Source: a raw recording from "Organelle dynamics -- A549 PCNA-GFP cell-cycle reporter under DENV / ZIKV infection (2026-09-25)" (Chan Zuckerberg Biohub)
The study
Live A549 human lung adenocarcinoma cells, endogenously tagged with PCNA-GFP, were left uninfected or infected with dengue or Zika virus at MOI 5 (70,000 cells seeded per well) and imaged in 3D on a correlative label-free and light-sheet microscope. The collection pairs a cell-cycle reporter with label-free images over the course of infection; 33 fields were filmed per condition.

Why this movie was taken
It is one of the dengue fields and was not chosen for what it shows, so it may be uneventful. Left panel: PCNA-GFP (white), a reporter of DNA replication foci in S phase. Right panel: label-free phase of the same field, one plane. No channel reports which cells are infected. 91 frames, 30 min apart, from 3 to 48 h after infection; virus was added before filming. 0.227 µm per pixel. Fluorescence is a projection that may not span the cells' whole depth, shown with fixed contrast and gamma 0.55; the brightest parts can saturate. Bleaching, drift and focus are uncorrected. Fields of one well can overlap, so they are not independent replicates.

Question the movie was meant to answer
Do the PCNA signal, cell-cycle behaviour and appearance of cells in a dengue-exposed culture change between 3 and 48 h after infection, and if so how and when?

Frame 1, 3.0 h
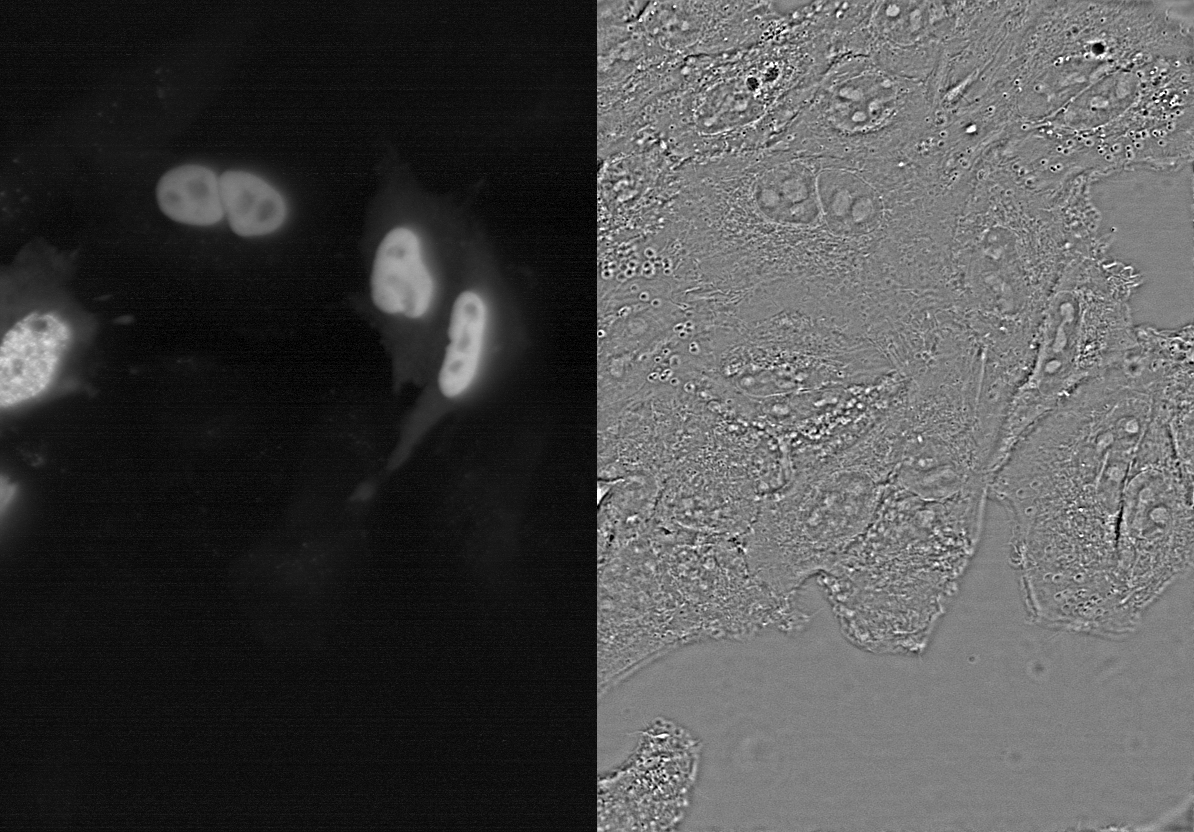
PCNA is the sliding clamp that encircles DNA and holds polymerases on the template. In G1 and G2 it is mostly diffuse in the nucleoplasm and excluded from nucleoli; in S phase it gathers at replication sites, first as many fine foci and later as fewer, coarser ones. Dengue virus, by contrast, copies its RNA genome on remodelled ER membranes in the cytoplasm, so any effect on PCNA would be indirect, through cell-cycle control, stress signalling or death. The movie asks whether such effects appear.

At 3 h, the A549 cells form a spread, adherent sheet bordering open substrate, with intact nuclei, prominent nucleoli and granules or vacuoles in several cytoplasms. Only a minority of the nuclei visible in phase carry clear PCNA-GFP, so the reporter follows just part of this population. One nucleus at the left edge is packed with foci and is in S phase. The others that can be read are smooth with dark nucleoli, consistent with G1 or G2, which PCNA alone cannot separate here. Two abutting, equally dim nuclei seem to share one cytoplasm, probably a binucleate cell. The elongated nucleus belongs to a spindle-shaped cell with a long tail. No cell is visibly rounded or dying; infection status is unknown, and 3 h is probably too early for overt damage.

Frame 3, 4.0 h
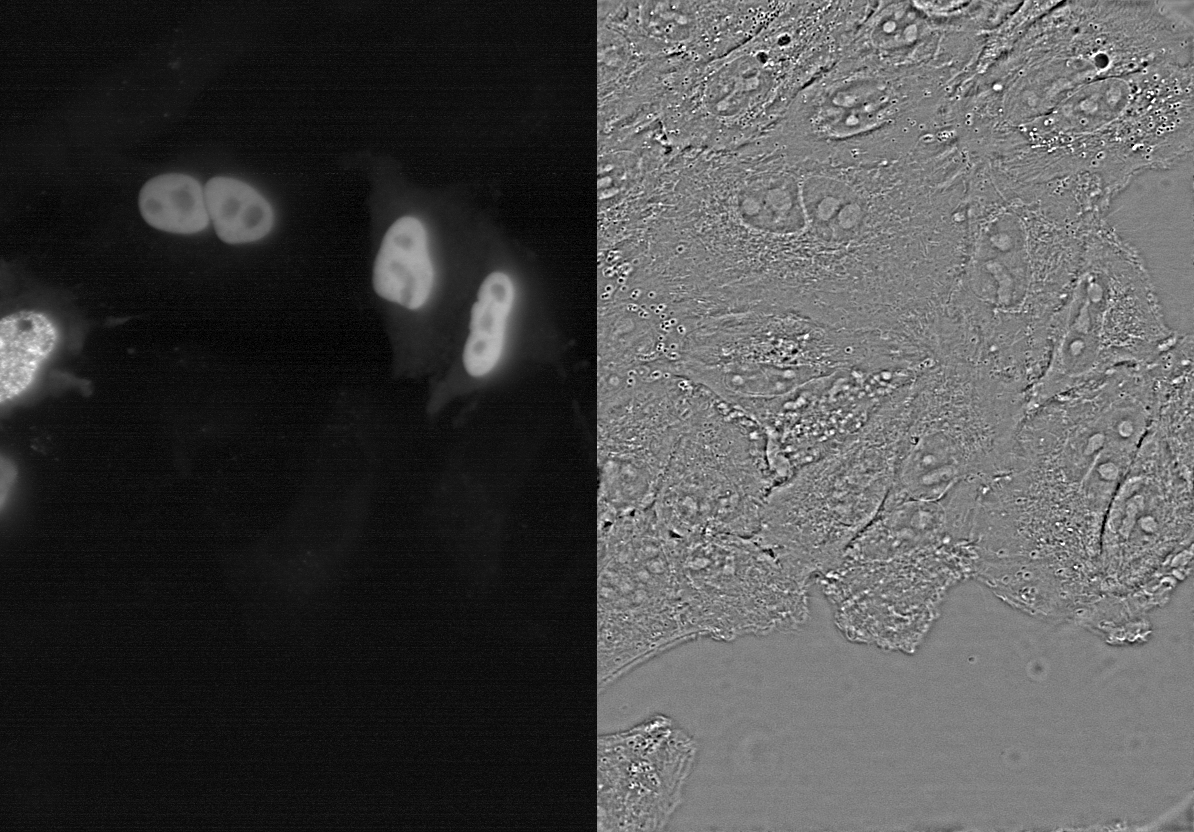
The spindle-shaped cell is migrating: it spreads a broad front into the neighbouring gap in the sheet and draws in its rear. Its PCNA-bearing nucleus moves toward that gap, and the long tail shortens by more than half over the hour. This is probably the usual crawling cycle, with actin pushing the front while actomyosin contraction and adhesion release pull up the rear. As the tail withdraws, the cleft it ran along at the sheet's lower free edge is filled by adjoining cells, mostly within the first half hour. Cells at an open border do this without infection, so it is not evidence of a viral effect.

Cell-cycle states hold. The S-phase nucleus at the left edge keeps its foci, as expected when S phase lasts many hours, and the other readable nuclei stay smooth, with PCNA excluded from nucleoli. The paired nuclei shift together and stay abutted, which supports their sharing one cytoplasm. No cell divides or rounds up.

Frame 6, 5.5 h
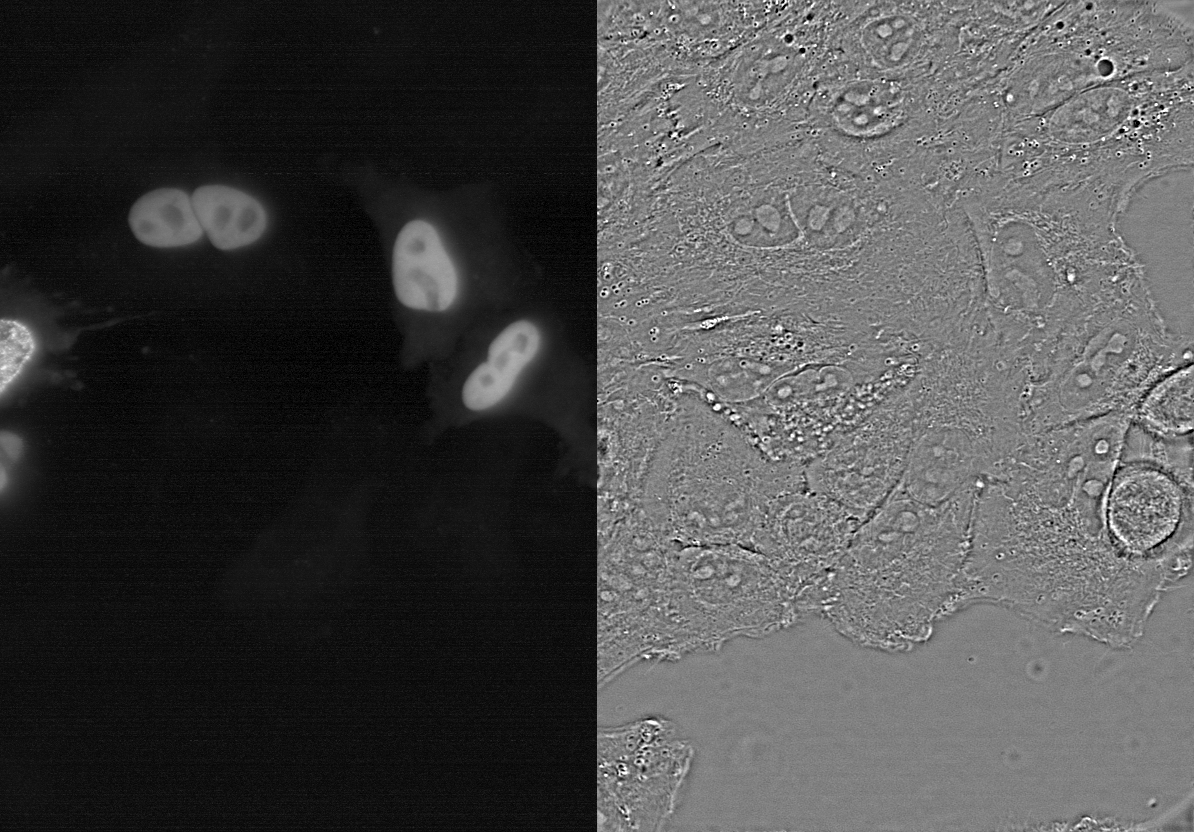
The sheet is still proliferating: one cell near its lower border appears to divide within about an hour. At 4.5 h it has pulled in its edges into a thick, sharply outlined body; by 5.0 h two separate bodies occupy its place, one oval and one spiky with what are probably retraction fibres; by 5.5 h both have flattened back into the sheet. Actomyosin contraction and adhesion loss, then respreading, would explain this sequence. Death is unlikely, since no debris or shrunken remnant is left.

At the right edge, a flat cell seen at 4.0 h with clear nucleoli becomes a smooth sphere by 5.5 h, and another rounded cell lies beside it. Mitotic entry is likely for the first, but early death or detachment remains possible. None of these cells carries clear PCNA-GFP, so the reporter cannot decide.

The readable PCNA-positive nuclei keep their states: the S-phase nucleus retains foci while drifting out of view. The migrating cell's nucleus turns and becomes indented, probably from mechanical squeezing.

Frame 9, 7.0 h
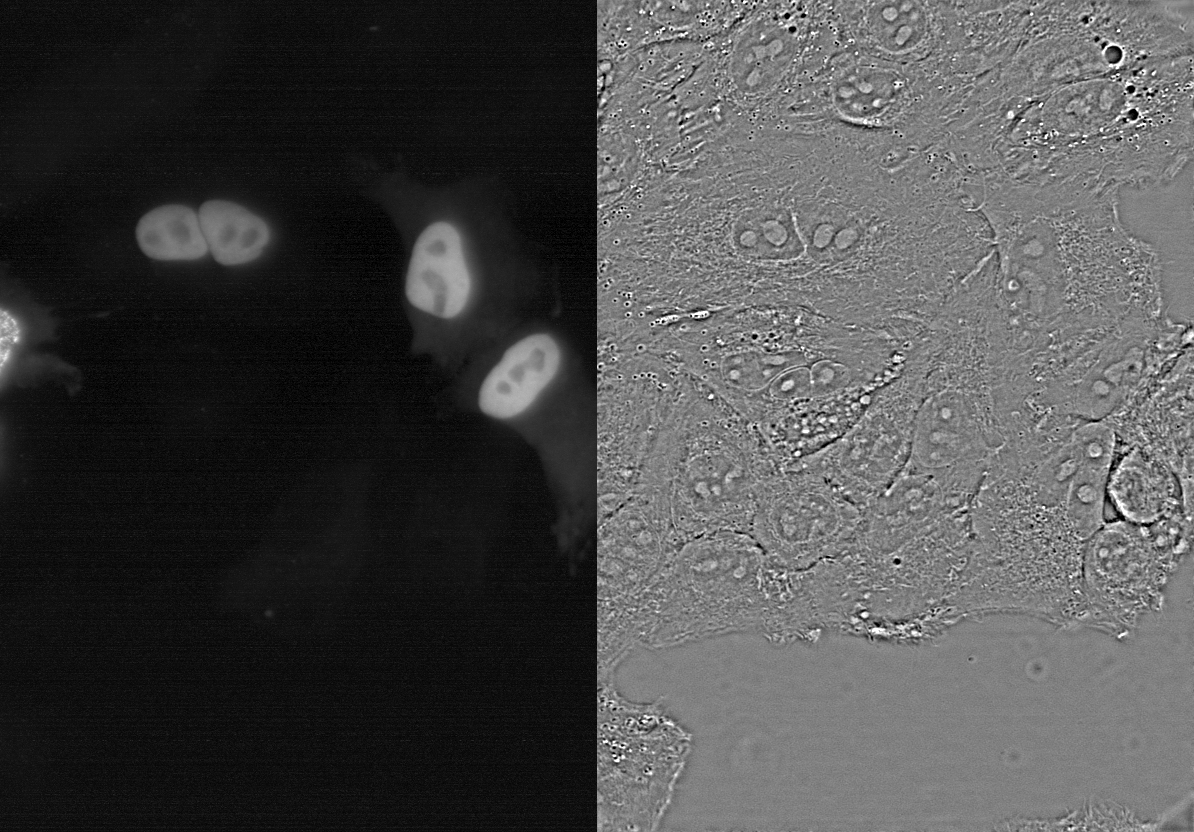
The rounded cell at the right edge has divided, which settles the doubt left at 5.5 h: it was in mitosis, not dying. By 6.0 h two smaller round bodies replace the single sphere. The lower daughter then flattens, and by 7.0 h it has a spread outline and a nucleus with nucleoli, so its nuclear envelope and nucleoli have probably reassembled. Its sister is still rounded, probably because it is slower to re-adhere in the crowded corner. Neither has clear PCNA-GFP, so the evidence is the phase shape alone.

The migrating cell's indented nucleus relaxes into a broader oval as its cytoplasm extends along the right side. This supports temporary squeezing rather than nuclear fragmentation. Next to it, another PCNA-positive cell ruffles and advances into the upper gap.

PCNA stays smooth and excluded from nucleoli in the readable nuclei, and foci persist in the S-phase nucleus now largely out of view. Division at 6 h shows no general mitotic block, though infection of these cells is unknown.

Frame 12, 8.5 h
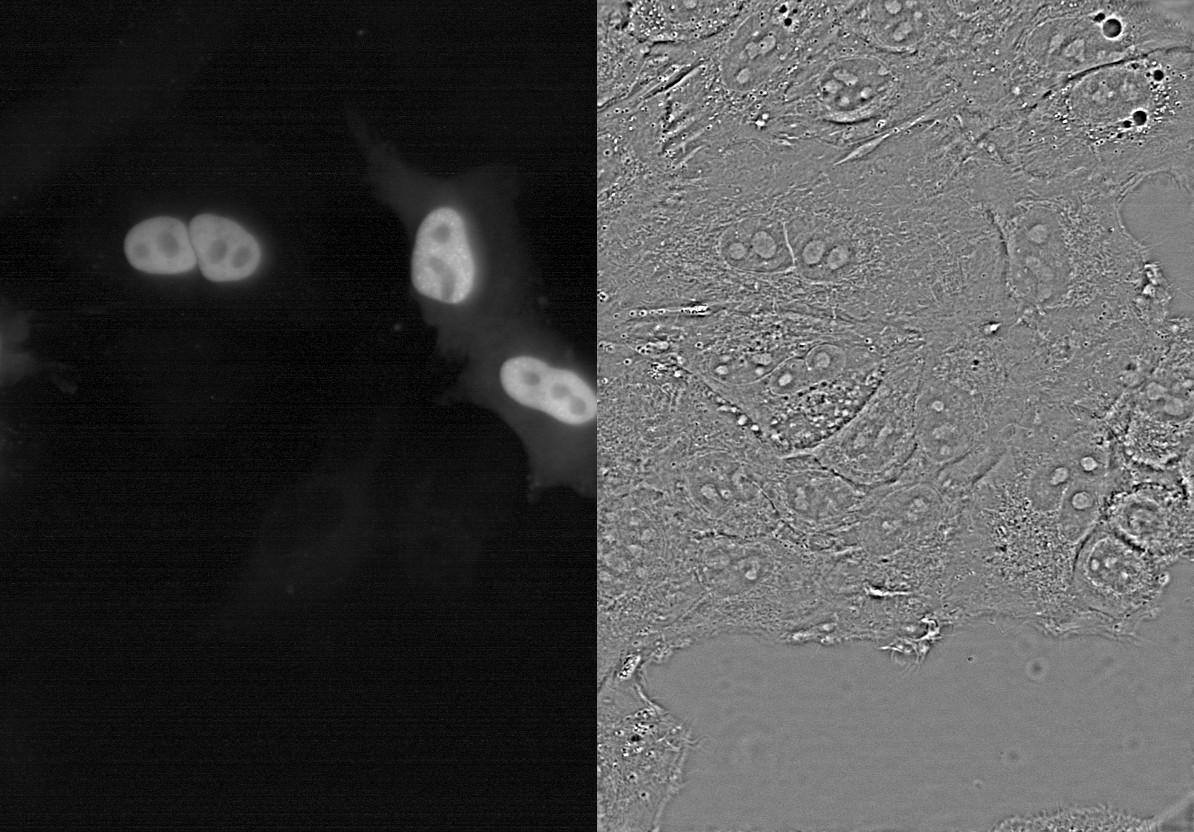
A PCNA-positive cell beside the migrating spindle-shaped cell has probably just entered S phase. Its nucleus is smooth at 7.0 and 7.5 h, has at most a faint grain at 8.0 h, and by 8.5 h is speckled with many fine foci outside its nucleoli. This fits PCNA being loaded onto DNA as early origins fire, and would place the cell in G1 before, resolving the earlier G1/G2 ambiguity. The migrating cell's nucleus shows a fainter grain at 8.5 h and may be following. Repair foci are possible, but many foci spread through the nucleus favour replication. The paired nuclei stay smooth, so a general focus change is a less likely explanation.

The migrating cell keeps crawling: its nucleus rotates and its trailing cytoplasm shortens. The late-spreading sister from the 6 h division has lost some of its rounded relief. The original S-phase nucleus has left view. If these cells are infected, dengue has not prevented S-phase entry by 8.5 h.

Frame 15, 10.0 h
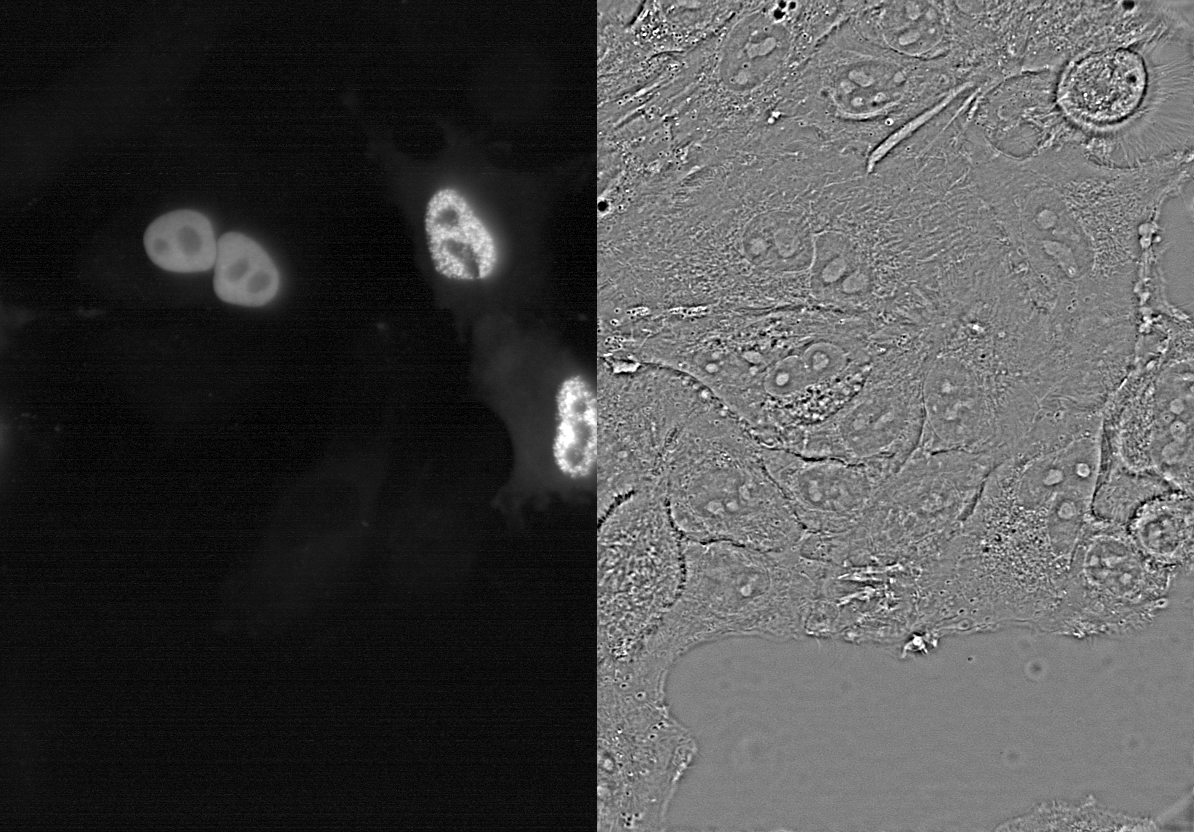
Both PCNA-positive neighbours, the migrating cell and the one beside it, are now clearly in S phase. This confirms the entry suspected at 8.5 h and places the migrating cell's earlier smooth state in G1. By 9.0 h, bright discrete foci replace the faint grain in both nuclei outside the nucleoli, and they become denser through 10.0 h as PCNA is probably loaded at more replication sites. Their near-simultaneous start suggests they may be sisters, though no shared division was seen. The paired nuclei slide past each other but stay smooth and in contact, so S-phase entry is not field-wide.

At the upper right, a flat cell with dark droplets rounds up between 9.5 and 10.0 h, leaving radiating retraction fibres on the substrate. Mitotic rounding is likely, but without clear PCNA-GFP only division or respreading would exclude early death. So far, replication initiation gives no sign of a dengue block, with infection of these cells unknown.

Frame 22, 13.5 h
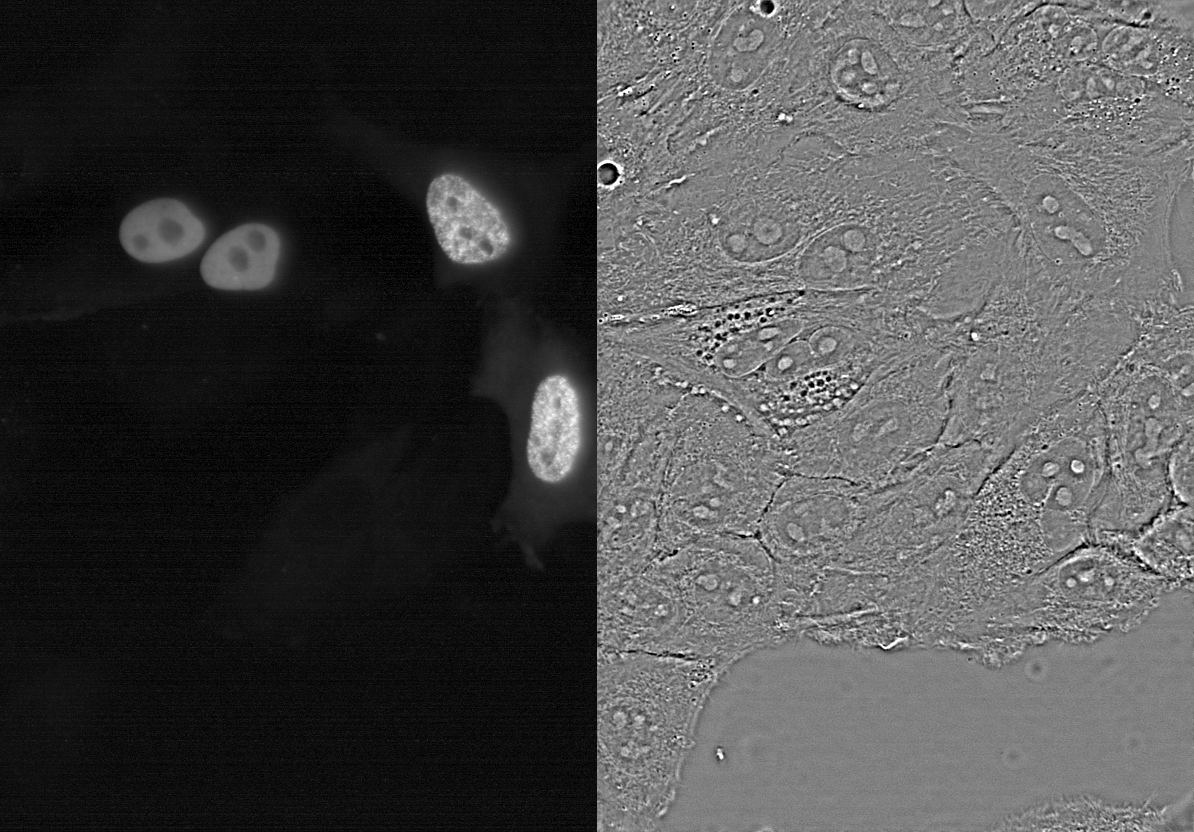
Both PCNA-positive neighbours are advancing through S phase. Their discrete foci gradually give way to a lower-contrast, mesh-like texture that fills more of the nucleoplasm, while the nucleolar voids shrink. This fits PCNA unloading from finished early replicons and loading where later origins fire, though nuclear rotation or focus could contribute to the blurring. Neither nucleus yet shows the few coarse foci of late S phase, as expected about 5 h after entry. The shared pace strengthens the idea that they are sisters, without proving it.

The upper-right rounded cell has probably divided: by 10.5 h granular, spreading bodies replace it, and flat nuclei with nucleoli lie there by 13.5 h, which argues against early death. The paired nuclei separate at about 11 h but stay smooth. No border is evident between them, so a binucleate cell remains likely.

A non-reporter cell gathers conspicuous droplets, perhaps lipid or lamellar bodies, around its nuclei; this is not specific to dengue. No death or replication block is apparent.

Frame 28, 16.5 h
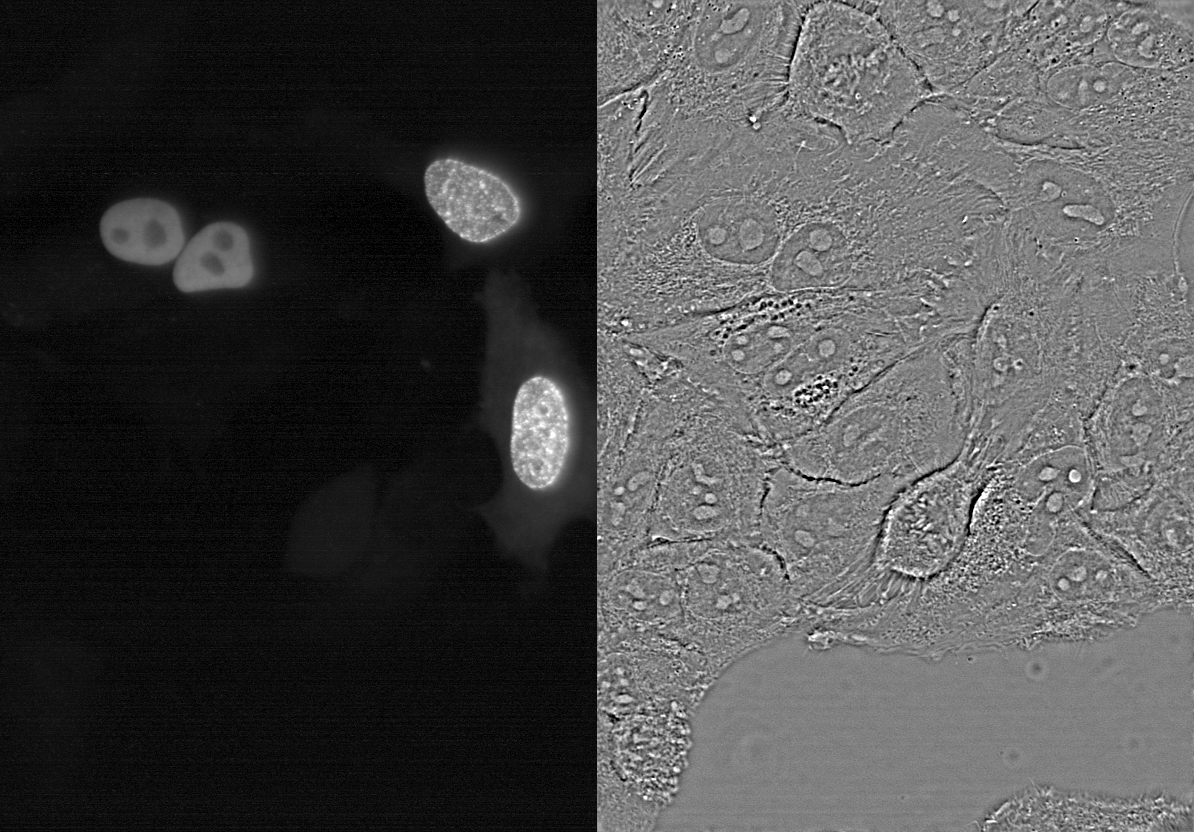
Both PCNA-positive neighbours have probably reached mid-S phase, about 8 h after entry. Their mesh resolves into discrete foci that increasingly line the nuclear rim, most clearly in the upper nucleus from 15.5 h, and the lower nucleus gains a ring around a nucleolus. This is the expected shift of PCNA from early-replicating internal euchromatin to heterochromatin at the lamina and nucleoli. The paired nuclei stay smooth.

Other cells enter mitosis. The cell at the lower-left corner is a sphere by 15.0 h and is respreading as a granular mass by 15.5 h; division is likely, though two daughters are not clearly resolved. By 16.5 h, two more cells have contracted onto retraction fibres. The one at the top loses its distinct nucleoli from 16.0 h, which fits nuclear disassembly. In the other, near the lower border, weak GFP gathers into a compact body without a visible nucleus. Early death remains possible for both until they divide. So far there is no sign of a culture-wide cell-cycle arrest.

